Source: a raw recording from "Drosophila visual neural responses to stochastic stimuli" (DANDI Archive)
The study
The authors image neurons of the motion-detection circuit in the optic lobe of living fruit flies viewing visual stimuli. They alter ion channel expression in single cell types and test how the timing of excitatory and inhibitory inputs affects the speed tuning of the direction-selective cells T4 (light edges) and T5 (dark edges).

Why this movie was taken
It is one of many recordings in the collection, from a female that, by its label, is a genetic control: it carries the slo (potassium channel) overexpression transgene with no target cell type. T4 and T5 express GCaMP6f, which brightens as calcium rises. Left panel: fluorescence. Right panel: dF/F against each pixel's 25th percentile in this clip, black -23.1% to white +175.1%. The clip covers 0 to 59.69 s (raw frames 1-780 of 12762), 4 raw frames averaged per movie frame, about 0.31 s apart, assuming 13 Hz (the series header says 3 Hz, taken as an error). The session included sine-wave gratings, but what was shown during this clip and when is not stored. No scale. Frames seem already motion-corrected, so black margins and jumps can occur; stripes or uniform flicker are probably stray stimulus light. Averaging hides fast events.

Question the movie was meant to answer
Where and when, if at all, does calcium change in T4 and T5 neurons of this control fly during the visual session?

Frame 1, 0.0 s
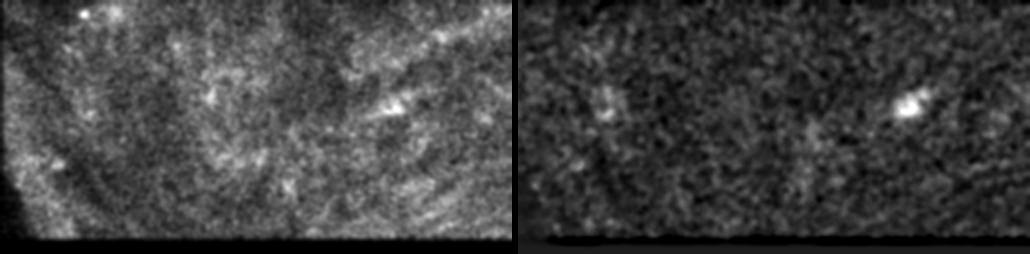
T4 and T5 are the first strongly direction-selective neurons in the fly's ON and OFF motion pathways. T4 dendrites in the medulla gather inputs about light edges, and T5 dendrites in the lobula gather inputs about dark edges. Each cell compares excitation and inhibition arriving from neighbouring points in visual space with different delays. In other work, motion in the preferred direction raises calcium in these cells, and their axons carry the signal to one of four lobula plate layers, sorted by direction. The study shifts input timing by altering ion channels in single cell types. This fly carries the slo transgene without a target driver, so its speed tuning should be close to normal.

At the start, most of the GCaMP6f-labelled tissue sits near its own baseline, with only noise-like variation in dF/F. The clear exception is one compact patch among streaked, fibre-like processes, bright in both raw fluorescence and dF/F, so a few neurites there already hold raised calcium. A weaker, partly ring-shaped rise lies across the neuropil, nearer the curved tissue edge; it could be a cluster of terminals or the cytoplasm around a nucleus. Such local activity could reflect a stimulus in those cells' receptive fields or spontaneous firing; the frame cannot separate these.

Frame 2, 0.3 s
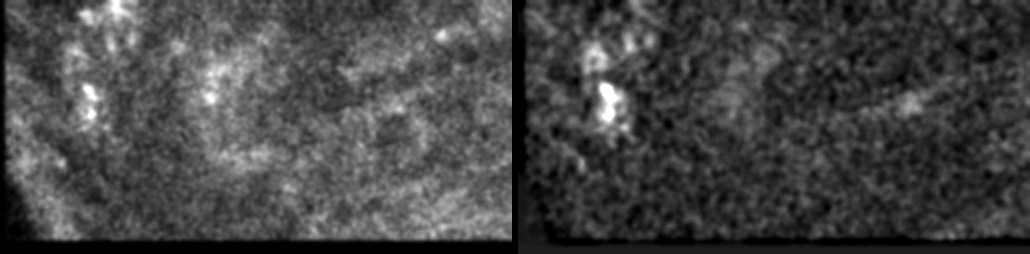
Calcium rises in a new group of neurites within about 0.3 s while the first group starts to fall. Near the curved tissue edge, the weak patch seen at the start has climbed to the top of the dF/F range and split into two joined lobes with smaller spots beside them. A ring-shaped profile and several puncta nearby have risen too, also in raw fluorescence, so a small neighbourhood of T4/T5 processes is now active. The lobes fit axon terminals or varicosities better than a single soma, though the ring remains ambiguous. A broad, weak rise also covers the central neuropil, perhaps many fine processes loading a little calcium each.

Meanwhile the patch among the streaked fibres has dropped to about half its starting dF/F, with a fainter signal along its process. Calcium entry there has probably stopped, leaving pumps to clear the cytosol.

The two sites probably belong to cells with different receptive fields or preferred directions, driven in turn by a stimulus; independent spontaneous activity is equally possible. Other control recordings also show a brief rise in their first second, so the start of scanning or of the display may drive part of this. The strong signals stay local, so this is not a uniform light artefact.

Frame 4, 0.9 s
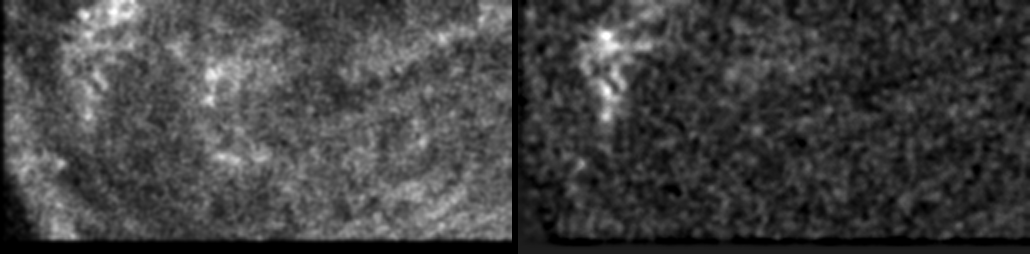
Activity stays within the same neighbourhood near the curved tissue edge but moves between its processes. The two joined lobes hold saturated dF/F at 0.6 s, the lower one slightly fuller, then drop by 0.9 s to thin, beaded profiles, dimmer in raw fluorescence too. Neurites just beside them, toward the top edge of the field, brighten meanwhile into a branching patch with a new peak. A stimulus sweeping across adjacent receptive fields would probably recruit retinotopic neighbours this way, since T4/T5 terminals keep the map of visual space; unsynchronised spontaneous activity would look similar over so short a time.

The ring opened into an arch and then merged with these branches, which argues against a soma and for neurites or terminals. Because outlines changed as well as brightness, a small focal shift may contribute. The fibre patch is nearly back at baseline, and the broad, weak rise in the central neuropil is fading as well, so strong calcium signals are now confined to the edge group.

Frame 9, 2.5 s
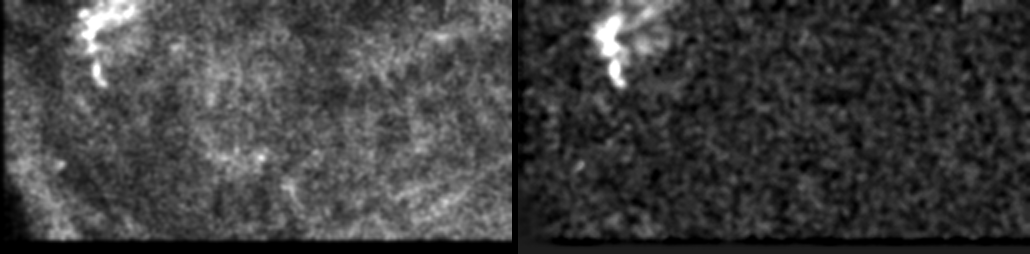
A few neurites near the top edge now seem to hold calcium high instead of passing activity along. Between 0.9 and 1.2 s the branching patch condenses into a saturated cluster with a short, elongated profile beside it, as the beaded processes farther from the edge fade. Both then stay bright to 2.5 s, in raw fluorescence too. The elongated profile thins briefly and refills, while adjoining neuropil holds a weaker, fluctuating rise.

A plateau outlasting the earlier 0.3 s decays probably means continued calcium entry, since pumps would otherwise lower the signal. Sustained drive from a grating or tonic spontaneous firing could supply it, whereas a single passing edge, the sweep suggested earlier, now fits less well. Saturation hides any modulation within the cluster.

The abrupt change in outline leaves another possibility: a focal shift may have brought brightly labelled neurites into the plane. The rest of the T4/T5 tissue stays near baseline, so any response remains local.

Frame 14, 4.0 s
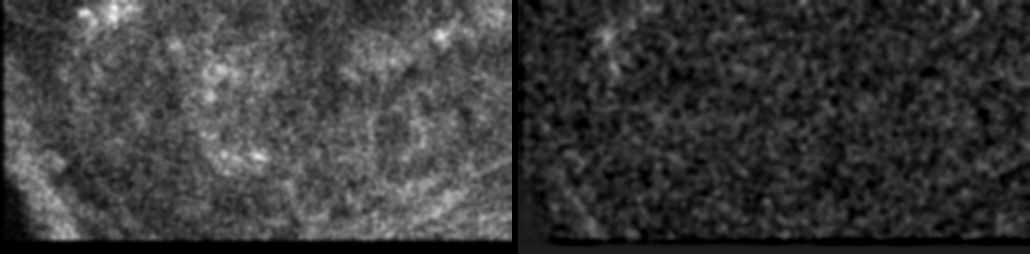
The active neurites near the top edge are now returning to resting calcium, ending the plateau. The weaker rise in adjoining neuropil fades first. The main cluster and its elongated neighbour stay saturated to 2.8 s, shrink slightly by 3.1 s, then fall together to a faint trace by 4.0 s. Calcium entry has probably stopped or tapered off while pumps and exchangers clear the cytosol. The decline takes about a second, slower than the earlier 0.3 s switches, perhaps because the calcium load was larger; saturation hides its true onset.

The processes dim in place with their outlines largely kept, which favours falling calcium over a focal shift for this phase. Part of the cluster remains bright in raw fluorescence although its dF/F is nearly baseline, so that remaining light reflects strong GCaMP6f expression or high resting calcium, not a response.

Their shared decay suggests branches of one cell, or cells losing common drive, such as a stimulus ending; spontaneous activity still fits. Elsewhere T4/T5 tissue shows no clear response.

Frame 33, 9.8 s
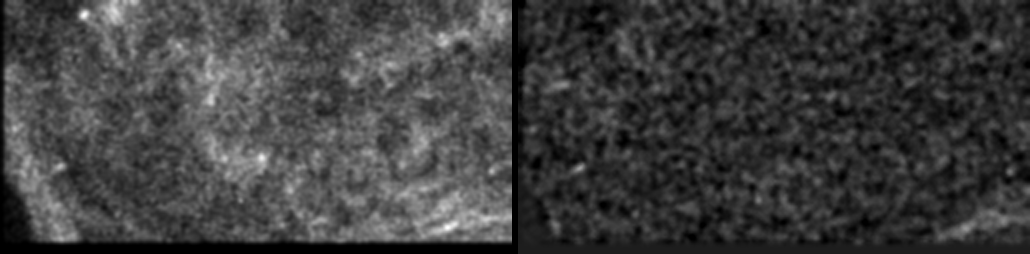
The T4/T5 processes near the top edge finish clearing calcium by 4.9 s, and the labelled tissue then rests for about three seconds with only noise in dF/F. The bright cluster persists in raw fluorescence throughout, confirming that its remaining light is baseline expression or resting calcium. No common drive, such as a grating exciting many cells in step, is evident here.

From 8.3 s, streaked fibres along the margin of the lower corner, away from the curved edge, brighten in both raw fluorescence and dF/F. They reach a moderate level by 8.9 s and hold it to 9.8 s. A few bundled neurites are probably active together, more weakly than the earlier cluster. Several other control recordings also become active near 8 to 9 s, which suggests that a shared stimulus event reaches these cells, although spontaneous activity remains possible.

At 9.8 s, small streaks and a faint rise appear near the curved edge and below the top cluster, while that cluster dims and changes outline. These one-frame changes fit a slight tissue shift. The fibre rise began more than a second earlier and kept its level while the surrounding tissue held its structure, so calcium explains it better than movement does.

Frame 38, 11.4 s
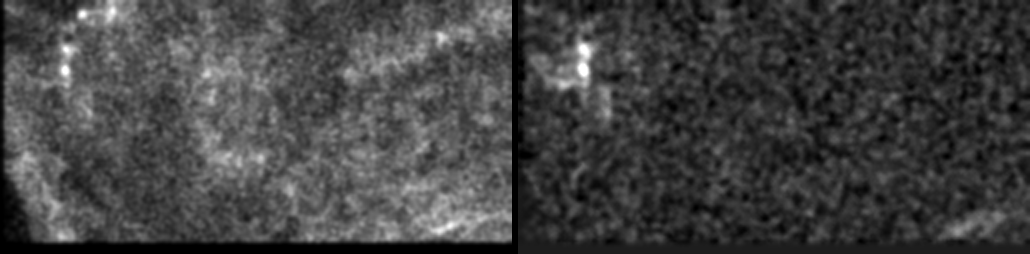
A small group of T4/T5 neurites near the curved edge, just below the persistent top cluster, becomes active again, probably in the same neighbourhood that led the opening seconds. From 9.8 to 11.1 s its calcium only flickers: one short process brightens at 10.5 s and fades by 10.8 s. By 11.4 s two adjacent rounded varicosities saturate in dF/F and stand out in raw fluorescence, with weaker rises in joined and neighbouring processes. Their bead-like form suggests boutons or swellings along one neurite, where calcium could enter through voltage-gated channels.

The streak at 9.8 s lies on this same process, so it was perhaps early local activity and not only the shift I suggested. The rest of the tissue stays steady, which argues against a large focal shift, though a small local movement remains possible. The lower-corner fibres stay modestly raised, slightly weaker, so the two sites do not change in step. Stimulus drive and spontaneous firing remain inseparable.

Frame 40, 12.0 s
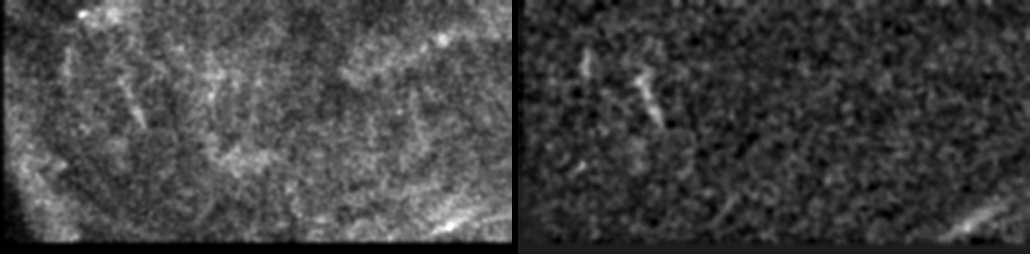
The two varicosities near the curved edge were only briefly active. They drop from saturation at 11.4 s to a moderate signal at 11.7 s and a thin, weak profile by 12.0 s. The process joined to them persists at 11.7 s, then returns to baseline. The decay suits a short calcium entry followed by GCaMP6f unbinding and pumping, unlike the earlier plateau.

At 12.0 s, a different, slender neurite deeper in the neuropil brightens along its visible length in dF/F and raw fluorescence. A depolarisation spreading through that branch could raise its calcium together; a cell with a neighbouring receptive field may be taking its turn, or firing spontaneously.

The lower-corner fibres sharpen and strengthen again, so their earlier weakening was not a steady decline. However, the top cluster and other raw outlines also change between frames, so a small focal shift may have helped reveal both the neurite and the fibres. Most T4/T5 tissue remains at baseline.

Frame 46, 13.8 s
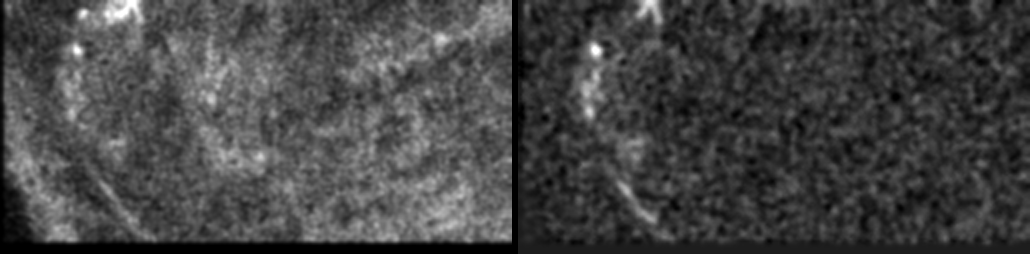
The active T4/T5 neurites change over again, in two steps. First, the slender deeper neurite loses its calcium signal in place between 12.0 and 12.9 s, while the lower-corner fibres reach their highest level so far at 12.3 to 12.6 s. One shared focal shift therefore explains the pair less well than I suggested. A compact varicosity just beyond the neurite's end rises to a modest peak at 13.2 s and then weakens, perhaps a neighbouring terminal taking its turn.

Second, from 13.5 to 13.8 s, a beaded process near the curved edge, part of the top cluster and a long, thin neurite farther along that edge brighten together, in raw fluorescence too. The straight neurite resembles an axon and the beads resemble boutons, so a depolarised cell, or several sharing input, could load them together; no continuous link is visible.

The lower-corner fibres decline smoothly from 12.6 s and are nearly at baseline by 13.8 s. Their fall starts before the edge group rises and lasts about a second, as pumps clearing calcium would produce. The surrounding tissue also keeps its structure, so an exchange of focal planes is unlikely, though a small shift is not excluded. A stimulus moving on to other receptive fields could explain the handover.

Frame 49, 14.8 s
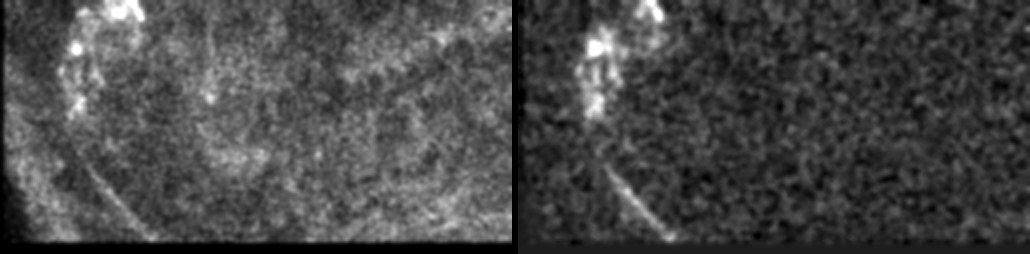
The T4/T5 processes near the curved edge are holding their calcium and recruiting neighbours, so this episode outlasts the brief varicosity event at 11.4 s. One bouton-like swelling stays saturated throughout, while the beads below it change little until 14.2 s. Fine branches beside them then rise at 14.5 s, and by 14.8 s a small arbour of parallel neurites and swellings is bright, in raw fluorescence too. Continued calcium entry with growing recruitment would produce this, perhaps as a stimulus drives cells with neighbouring receptive fields or as spontaneous firing builds. The persistent bouton favours real activity, but the newly resolved branches could partly have moved into focus.

The top cluster and the long thin neurite both weaken at 14.2 s and recover by 14.5 s, while the bouton does not. That could be shared drive or a small shift of the plane. The weak patch between the beads and the thin neurite fades, and the lower-corner fibres stay at baseline, so activity remains local.

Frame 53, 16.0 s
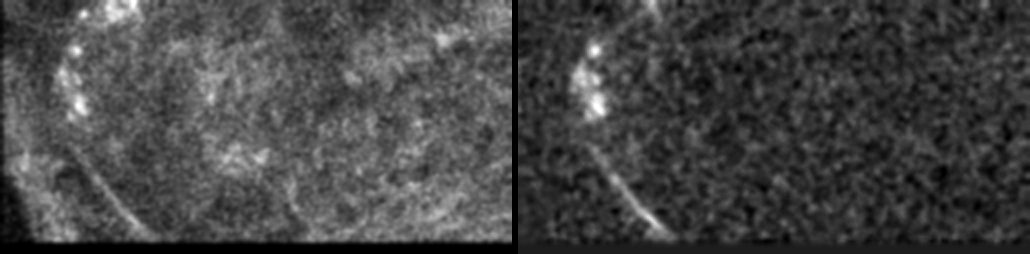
The recruited T4/T5 side branches lose their calcium signal while the beaded process beside them stays active, so the spread seen at 14.8 s was brief. The parallel neurites merge and weaken at 15.1 s and are nearly gone by 15.4 s, leaving a chain of bright swellings, also in raw fluorescence. The upper bouton passed its peak at 14.8 s and declines, while the lowest swelling keeps a strong signal and a small neighbouring process rises again by 16.0 s. Calcium entry probably continues in the lower swellings while the side branches clear theirs, or those branches left the focal plane, since outlines change between frames.

The long thin neurite climbs to its own peak at 15.7 s, and a faint trail reaches from it toward the beads at 15.1 and 15.7 s. Its plateau matches the lowest swelling better than the upper bouton, which tentatively supports one axon joining that swelling, where I earlier saw no link. The top cluster drops toward baseline in dF/F, so it is not in step with them. Such persistence fits sustained stimulus drive or tonic spontaneous activity.

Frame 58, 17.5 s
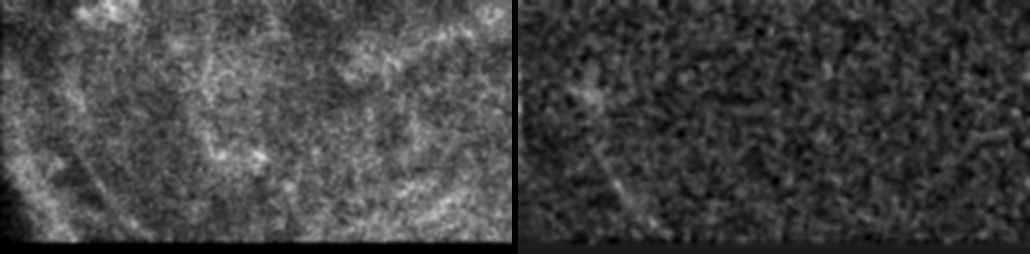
The beaded T4/T5 process and the long thin neurite return toward resting calcium together, ending the episode that began near 13.5 s. The upper bouton fades first, while the lowest swelling stays near saturation until 16.3 s. The swellings then blur into a moderate patch that lasts to 16.9 s and is only a trace by 17.5 s. The thin neurite holds most of its signal to 16.3 s and has fallen below half its peak by 17.2 s, leaving a weak line at 17.5 s. Calcium entry has probably stopped while pumps and exchangers clear the cytosol, over about a second as after the first plateau.

The near-shared decline of the lowest swelling and the neurite, with a weak trail still between them, modestly supports one axon with boutons, though cells losing common drive would look alike. The thin neurite fades in place and stays visible in raw fluorescence, which argues against it simply leaving focus; the beads' changing outlines leave some shift possible. Both sustained episodes lasted roughly three seconds, perhaps hinting at stimulus periods, but two cannot exclude spontaneous activity.

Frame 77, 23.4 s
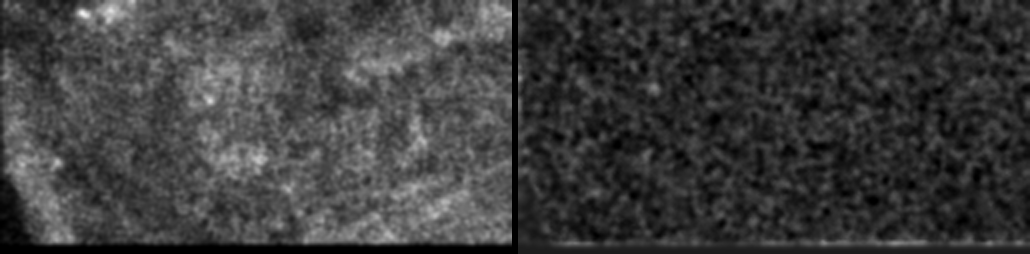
The T4/T5 neurites finish clearing their calcium and the labelled tissue then rests almost completely. At 18.5 s the beaded process keeps only a faint patch, and the long thin neurite shows a last weak streak at about 19 s. After that, one event stands out: a short neurite where the fibres meet the side of the field flashes at 20.6 s in dF/F and raw fluorescence and has mostly faded 0.3 s later. It could be a brief calcium entry or a process crossing the focal plane for one frame. Elsewhere nothing rises beyond noise to 23.4 s.

The thin neurite also fades from raw fluorescence after 17.5 s, so its earlier visibility probably depended largely on raised calcium, since GCaMP6f is dim at rest; slow drift out of focus could add to this. The top cluster stays bright without any dF/F rise, as in the previous rest.

Without effective excitation, pumps and exchangers would keep these cells near resting calcium. The cell-free corner has been brighter since about 10 to 12 s, by about the same absolute amount as the neuropil, and stays so until about 22 s. This is probably stray stimulus light, so the display was probably lit through most of this rest and showing nothing that drives these cells strongly. The bright lower margin at 23.4 s comes from a small tissue shift.

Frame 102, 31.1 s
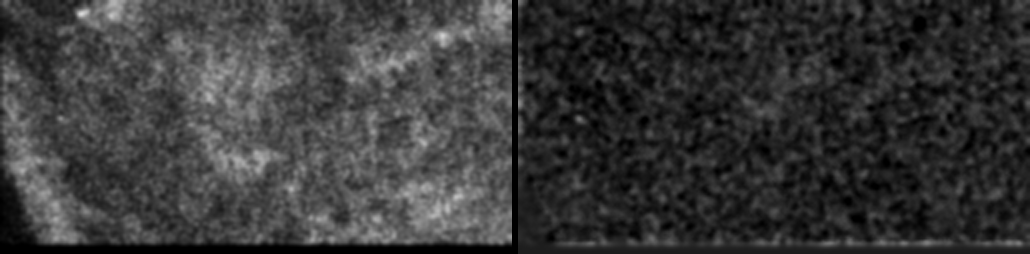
The T4/T5 tissue stays near resting calcium for most of this stretch, extending the quiet period, and one strand of fibres in the lower corner provides the only clear exception. These neurites are at baseline at 27.1 s, begin to rise at about 28.0 s, peak along an elongated segment at 28.6 s in both dF/F and raw fluorescence, and are back near baseline by 29.8 s. The signal is moderate. A brief depolarisation of one or a few neurites could load the segment with calcium, which pumps would then clear.

This strand lies deeper in the tissue than the fibres at the field margin that were active from about 8 to 13 s, and those show no rise now. Neighbouring bundled neurites can therefore be active separately, probably because they belong to cells with different inputs.

The fibres' raw texture also changes from streaks to a blurred patch by 29.8 s, so neurites passing through the focal plane could contribute. The neurites near the curved edge do not join in, and the top cluster stays bright without dF/F. That argues against a drive common to the whole field, while stimulus-evoked and spontaneous activity in these few neurites both remain possible.

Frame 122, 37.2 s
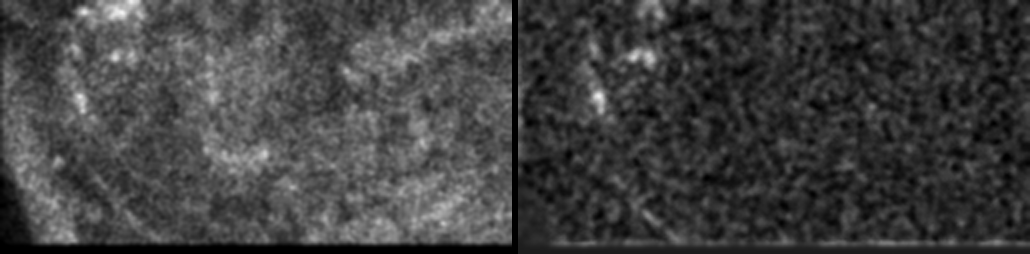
The long quiet period ends as two separate groups of T4/T5 neurites load calcium in turn. Lower-corner fibres near the field margin begin to rise at about 32.6 s, form bright parallel streaks in raw fluorescence, peak near 34 s and are nearly back to baseline by 35.1 s. They overlap partly with the fibres active from 8 to 13 s and not with the deeper strand that rose at 28.6 s. Near the curved edge there is only a faint patch at 36.3 s. By 37.2 s the elongated process there, a pair of bouton-like swellings beside it, part of the top cluster and the long thin neurite are all bright in dF/F and raw fluorescence.

Much of this second group also rose together at 13.8 s. Its return supports shared input, or branches of one cell, over chance coincidence. A repeated shift into the same focal plane could also reveal the same set, since the top cluster changes outline.

The order also repeats: marginal fibres first, then the edge group, about 24 s after the previous such sequence. Other control recordings are active near 8 to 13 s and again near 33 to 35 s. The marginal fibres therefore probably follow a repeated stimulus. The edge group comes later than those shared times, so its link to the stimulus is weaker.

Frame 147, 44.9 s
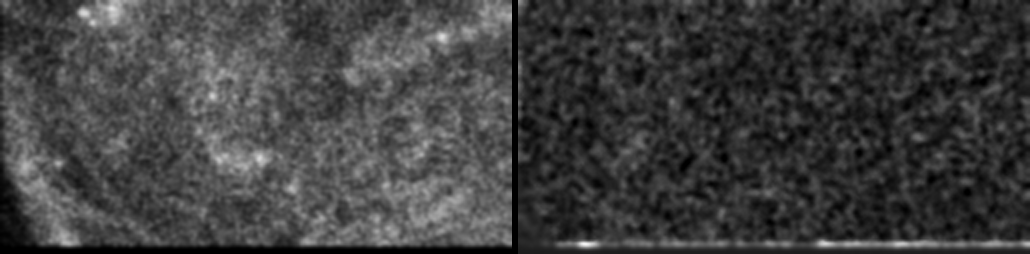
The reactivated T4/T5 group near the curved edge returns toward resting calcium, and the tissue then goes quiet again. By 38.5 s the paired boutons and top cluster have almost lost their signal, while the lowest swelling keeps a moderate, broadened patch and the long thin neurite stays raised. A faint trail now runs from that swelling toward the thin neurite, again supporting one axon with boutons. The paired boutons fade sooner, so they may belong to another cell or clear calcium faster. By 39.7 s only traces remain.

At about 41 s the top cluster brightens in raw fluorescence and gains a weak dF/F rise, with a hint in the lowest swelling. This is gone by 42.5 s and could be a small calcium entry or slight movement.

Through 44.9 s little exceeds noise. The episode lasted roughly two to three seconds, like the earlier ones, and began about 23 s after the previous one at this site. Other control recordings repeat their activity patterns at about 12 and 24 s, so a repeating stimulus could set this interval. With only a few episodes, and this one starting after those flies have responded, spontaneous activity still fits. Pumps probably hold calcium low while excitation is absent or ineffective.

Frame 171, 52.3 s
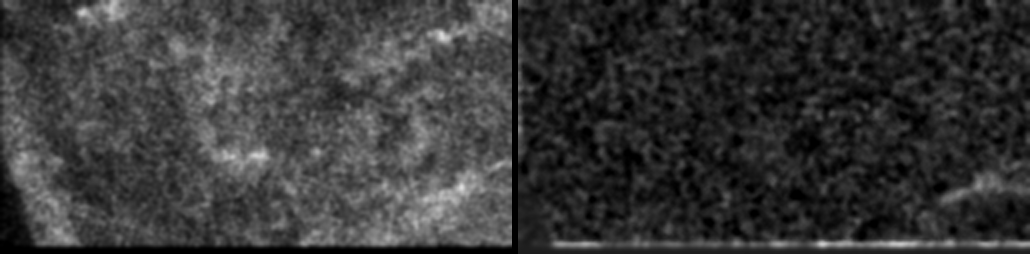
The labelled T4/T5 tissue stays close to resting calcium for about six more seconds, and then one strand of the lower-corner fibres loads calcium. Before that, only the long thin neurite near the curved edge shows a weak, slow rise at about 48 to 50 s, with faint parallel streaks at 50.2 s, far below its earlier episodes. By 52.3 s an elongated segment of the lower-corner fibres with a broader middle is moderately raised in dF/F, and the same fibres stand out as a bright streak in raw fluorescence. The signal rose within about 1.2 s. A depolarisation shared along one neurite, or a few bundled ones, could load the segment together.

This is the deeper strand that rose at 28.6 s, and not the marginal fibres active from 8 to 13 s and near 34 s. Its two rises are about 24 s apart, the interval at which other control recordings also repeat their activity, so a repeated stimulus could drive it. Two rises are too few to exclude spontaneous activity.

The edge group and top cluster stay near baseline, so the two sites probably have separate inputs. Slightly darker dF/F beside the fibres suggests they may have shifted sideways or through focus, so movement could account for part of the rise.

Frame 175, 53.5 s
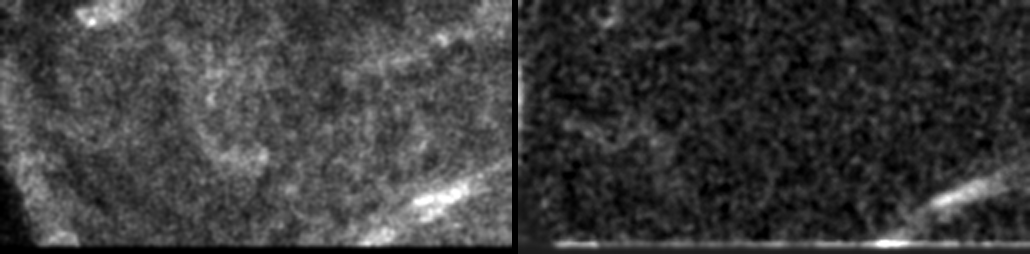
The lower-corner fibres keep accumulating calcium, so the rise at 52.3 s was the start of a stronger episode. Their dF/F climbs modestly to 52.9 s, becomes brightest in one short stretch at 53.2 s, and by 53.5 s nears the top of the range along a longer segment. Raw fluorescence follows, and a second bright stretch appears where the bundle meets the field's lower margin. A build-up over more than a second suggests continued calcium entry outpacing clearance, perhaps from repeated depolarisation or the recruitment of neighbouring fibres. The gradual climb fits a single focal jump less well, although the fibres' outline changes from frame to frame.

At 53.5 s the top cluster also brightens, with a weak ring in dF/F, and a faint wavy trail appears near the curved edge. Appearing in one frame as raw outlines sharpen, these could be early activity or a small tissue shift, which may also have boosted the fibres' last step.

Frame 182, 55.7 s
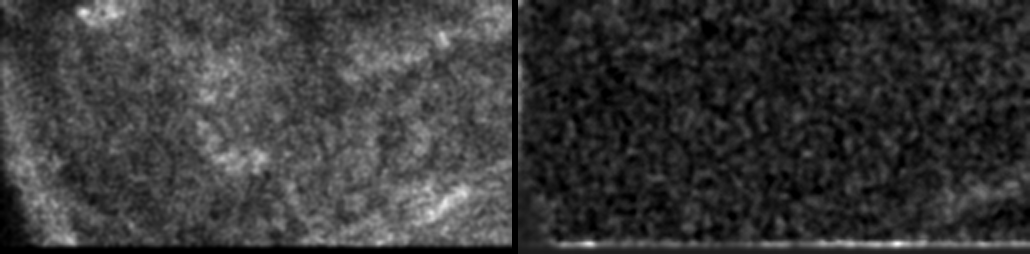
The lower-corner fibres reach their highest calcium of this episode and then clear most of it in about a second. Their dF/F saturates along a short stretch at 53.8 s and resolves at 54.2 s into at least two closely spaced strands, so several bundled neurites, or branches of one cell, are probably active together. By 54.8 s the saturated stretch has shrunk, although a moderate rise continues along the bundle to the field edge. The whole segment then fades to a trace by 55.7 s, with raw fluorescence following.

Calcium entry has probably ended while pumps and exchangers clear the cytosol, as after the earlier edge-group episodes. The fibres dim largely in place and a raw streak remains, which favours falling calcium over loss of focus, though their changing texture allows some movement.

The wavy trail and top-cluster ring of 53.5 s vanish within a frame or two, so they were probably a small shift. The edge group stays at rest, again keeping the two sites independent.

